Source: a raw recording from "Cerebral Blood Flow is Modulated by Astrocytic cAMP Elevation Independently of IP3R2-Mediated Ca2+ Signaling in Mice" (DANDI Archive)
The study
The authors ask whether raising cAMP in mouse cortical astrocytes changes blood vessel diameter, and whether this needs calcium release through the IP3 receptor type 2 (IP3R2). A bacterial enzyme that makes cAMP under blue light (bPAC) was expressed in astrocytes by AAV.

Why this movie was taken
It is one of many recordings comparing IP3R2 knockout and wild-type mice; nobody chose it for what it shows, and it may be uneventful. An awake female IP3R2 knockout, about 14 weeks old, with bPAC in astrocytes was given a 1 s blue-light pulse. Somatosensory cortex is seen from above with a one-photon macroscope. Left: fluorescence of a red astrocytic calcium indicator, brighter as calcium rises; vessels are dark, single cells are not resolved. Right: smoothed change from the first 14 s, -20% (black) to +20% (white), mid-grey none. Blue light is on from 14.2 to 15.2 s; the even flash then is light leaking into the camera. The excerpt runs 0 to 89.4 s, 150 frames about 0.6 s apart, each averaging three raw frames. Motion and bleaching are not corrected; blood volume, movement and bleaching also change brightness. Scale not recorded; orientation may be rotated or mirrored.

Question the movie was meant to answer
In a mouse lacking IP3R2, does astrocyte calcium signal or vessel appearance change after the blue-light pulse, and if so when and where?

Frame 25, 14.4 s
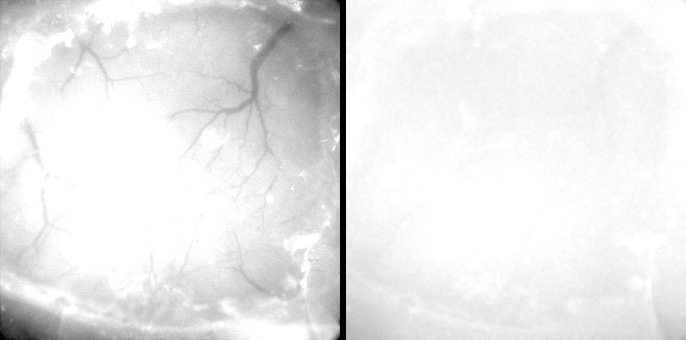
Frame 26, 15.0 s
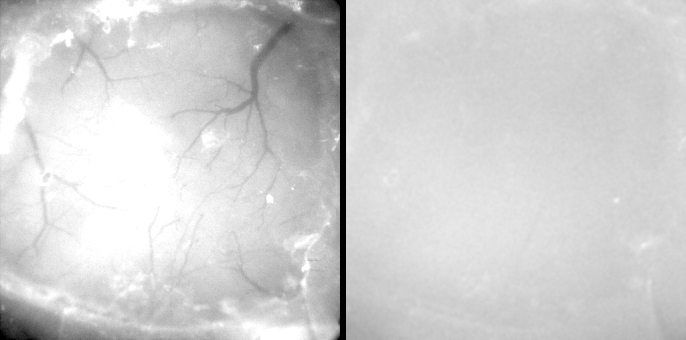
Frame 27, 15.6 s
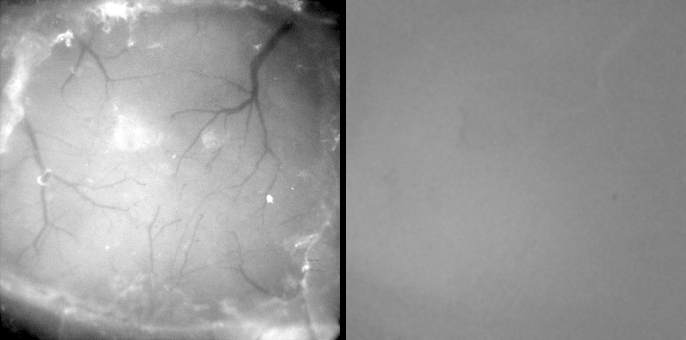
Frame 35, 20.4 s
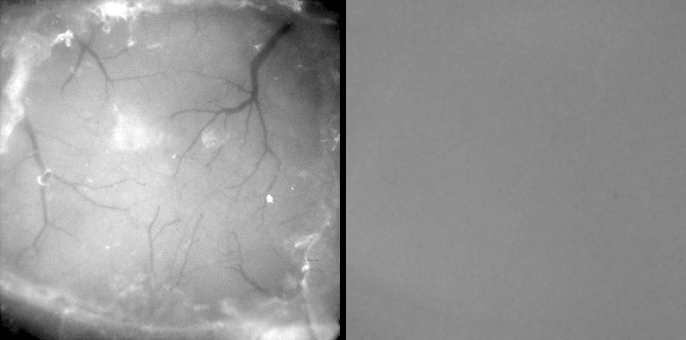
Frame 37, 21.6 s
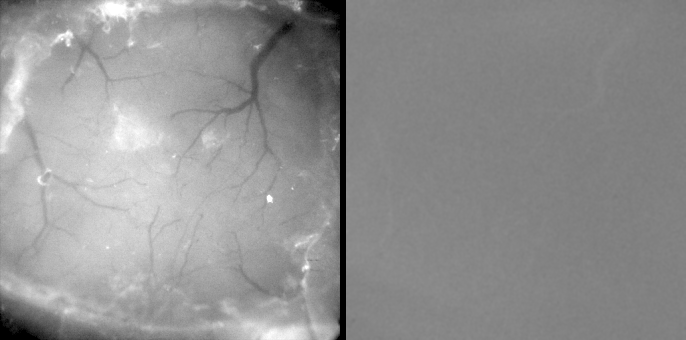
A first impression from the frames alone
Astrocyte indicator signal keeps rising in the dark after the pulse, despite missing IP3R2. Seen: after the light is off, central and lower-left cortex is about 4-5% above baseline at 15.6 s, about 5-6% at 16.8-17.4 s, and about 1% or less in most places by 21.6 s. Known: photoactivation of a red indicator should only decay once the light stops. One vessel in the region darkens during the rise, which suggests more blood, and more blood should dim the tissue. Inference: at least part of the rise comes from a slower process. Candidates are calcium entry into astrocytes across the membrane, release through another IP3 receptor type, and pH change. The late increment is only about 1%, comparable to pre-light wander, so this trial alone is weak. The notes report the same late rise in other recordings.

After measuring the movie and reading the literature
Brain glow keeps rising after blue light stops
After a one-second blue flash, the red calcium-sensor signal over mouse cortex climbs further in the dark before fading; the climb is no larger than background wander in this recording but exceeds it in four of four others, including a mouse that has the calcium channel, and without a recording lacking the light-driven enzyme a sensor artefact cannot be excluded.

The test that would decide this finding cannot be run here: no movie offers blue light and the red indicator without the cAMP-making enzyme. What follows is about timing, not cause.

Astrocytes in this mouse lack IP3R2, the main release channel for their stored calcium. The first reader saw the indicator signal climb for about two seconds after a one-second blue pulse. The numbers are right (5.14 to 5.94 % in lower-left cortex, 1.3 % by 21.6 s). But the climb in this movie is within ordinary wander by every test I made: p=0.16 and 0.24, 0.08, 0.25, and 18 of 107 light-free lags as large. A shoulder relative to the later decay (3.9 % against 6.9 % extrapolated) is suggestive only.

The other recordings carry the finding. In the unsmoothed left panel, with one fixed region, four of four exceed their wander: +2.46, +3.42 and +1.31 % in knockouts, +2.10 % in the wild type; no light-free lag is as large in three, and 4 of 107 in the weakest. Altogether four of five movies, from four mice. The leak shows that frame 27 is already dark, and image shift is at most 0.25 pixel. Averaging, smoothing or excerpting would not produce the rise, though timing is limited to 0.6 s.

The cause is open. The premise that photoactivation can only decay is unsafe. After a one-second blue pulse R-GECO1 brightens without calcium and dims with it, recovering in about 0.6 to 1 s. In living brain, RdLight1 peaks about 0.1 s after a 4 ms pulse, without any opsin, the nearest known case. Here the peak mostly comes 1.2-2.4 s after light-off and the fall takes several seconds, so a slower process is plausible. Against that: the fits are poorly constrained, most of the rise in two movies is over within one frame, late and early maps agree poorly in the main movie (r=0.34), and the indicator is unnamed.

The blood argument is only faintly supported. Vessel pixels rise with the tissue, by 0.13-0.28 % less than neighbours in five of five movies; the large vessel does not widen. Dilation by light would dim tissue; constriction of unresolved vessels is not excluded.

The rise appears in knockout and wild type alike, so it says nothing about IP3R2 by itself, and a single wild-type movie permits no comparison. The source paper could not be read; it may plot these traces.

Verdict: a further rise in the dark in four of five movies, not established in this one, and of unproven cause. It is best treated as a slower instance of known blue-light effects on red sensors until a no-bPAC control is shown. Calcium driven by cAMP without IP3R2 stands at about one in six.

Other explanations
1. Indicator photophysics alone (about 40 %). For: blue light brightens mApple-type sensors without calcium. R-GECO1 brightens when calcium-free but dims about 40 % when calcium-bound after a 1 s 488 nm pulse, recovering with constants of 0.56 and 1.01 s; a recovering dip would rise in the dark (inference). RdLight1 peaks about 115 ms after the onset of a 4 ms pulse, without opsin. So the first reader's premise, that photoactivation can only decay, is not safe. Against: delays and decays here are longer; mRuby-based indicators do not photoswitch.
2. Spontaneous wander: enough for the main movie's late increment (18 of 107 lags as large); not for three others (0 of 107), marginal for rec_16130086 (4 of 107; whole field 8 of 107).
3. Blood volume. For: light alone dilates vessels; one spontaneous mode carries 85-97 % of wander; vessels rise less than neighbours in 5 of 5 movies, by 0.13-0.28 %, a slight darkening relative to tissue as the first reader said. Against: dilation should dim tissue, and the vessel width is steady. Constriction of unresolved vessels would brighten tissue and is not excluded.
4. Motion, focus: shift at most 0.25 px, broad smooth pattern; unlikely.
5. Uniform change of the yellow lamp: strong-minus-weak differences still rise in 4 of 5; unlikely as sole cause.
6. pH or metabolism: untested.

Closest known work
Nearest: PMC11095934 (opened in part). Same: blue light alone evokes a delayed transient, outlasting the pulse, in a red mApple sensor in living brain. Differs: dopamine sensor, striatum, peak about 0.12 s, decay 0.42-0.52 s, no bPAC.
PMC3586699 (opened): R-GECO1 photoactivation of opposite sign with and without calcium, 0.56-1 s; purified protein and worms.
PMC4846379 (opened in part): jRGECO1a photoswitches, jRCaMP1a does not.
PMC13167472 (opened in part): RCaMP3 also photoswitches.
PMC5290324 (opened in part): light alone dilates vessels without raising astrocyte calcium.
PMC10487464 (opened in part): optogenetic Gq calcium without diameter change; cites residual calcium in IP3R2 knockouts.
PMC6981284 (opened in part): noradrenaline, astrocyte calcium and cAMP; no bPAC passage found.
Left as new: only the slower timing (1-2 s rise, several-second fall) in IP3R2 knockout cortex with bPAC, of unknown cause.

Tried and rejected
- Corrected after re-checking: I had written that vessel pixels brighten less because they hold less indicator. Against local neighbours they are brighter at frame 27 in 4 of 5 movies, so I withdraw it. I had also written p<0.001; the nulls have only about 107-122 lags, so counts are given.
- Flash frames 25-26: right panel clipped at 20 %, left panel 4-34 % saturated or black; kinetics during light unusable.
- Leak map as dose map: late rise correlates poorly (0.07-0.41), which speaks weakly against a simple dose-driven late component, but the map is partly saturated.
- Genotype: one wild-type movie, male, 20 weeks, with the largest early step and later humps; no claim.
- Vessel depth and area proxies noisy and inconsistent.
- Startle session: no pulse, not a control.
- Processing: three-frame averaging cannot create a rise between separate dark frames but limits timing to 0.6 s; right-panel smoothing and 20 % clipping ruled out as cause because the left panel gives the same rise; uncorrected bleaching slopes downward; excerpting starts before the pulse and cannot create it. 8-bit contrast and gamma were inverted. Raw sub-frames are unavailable.

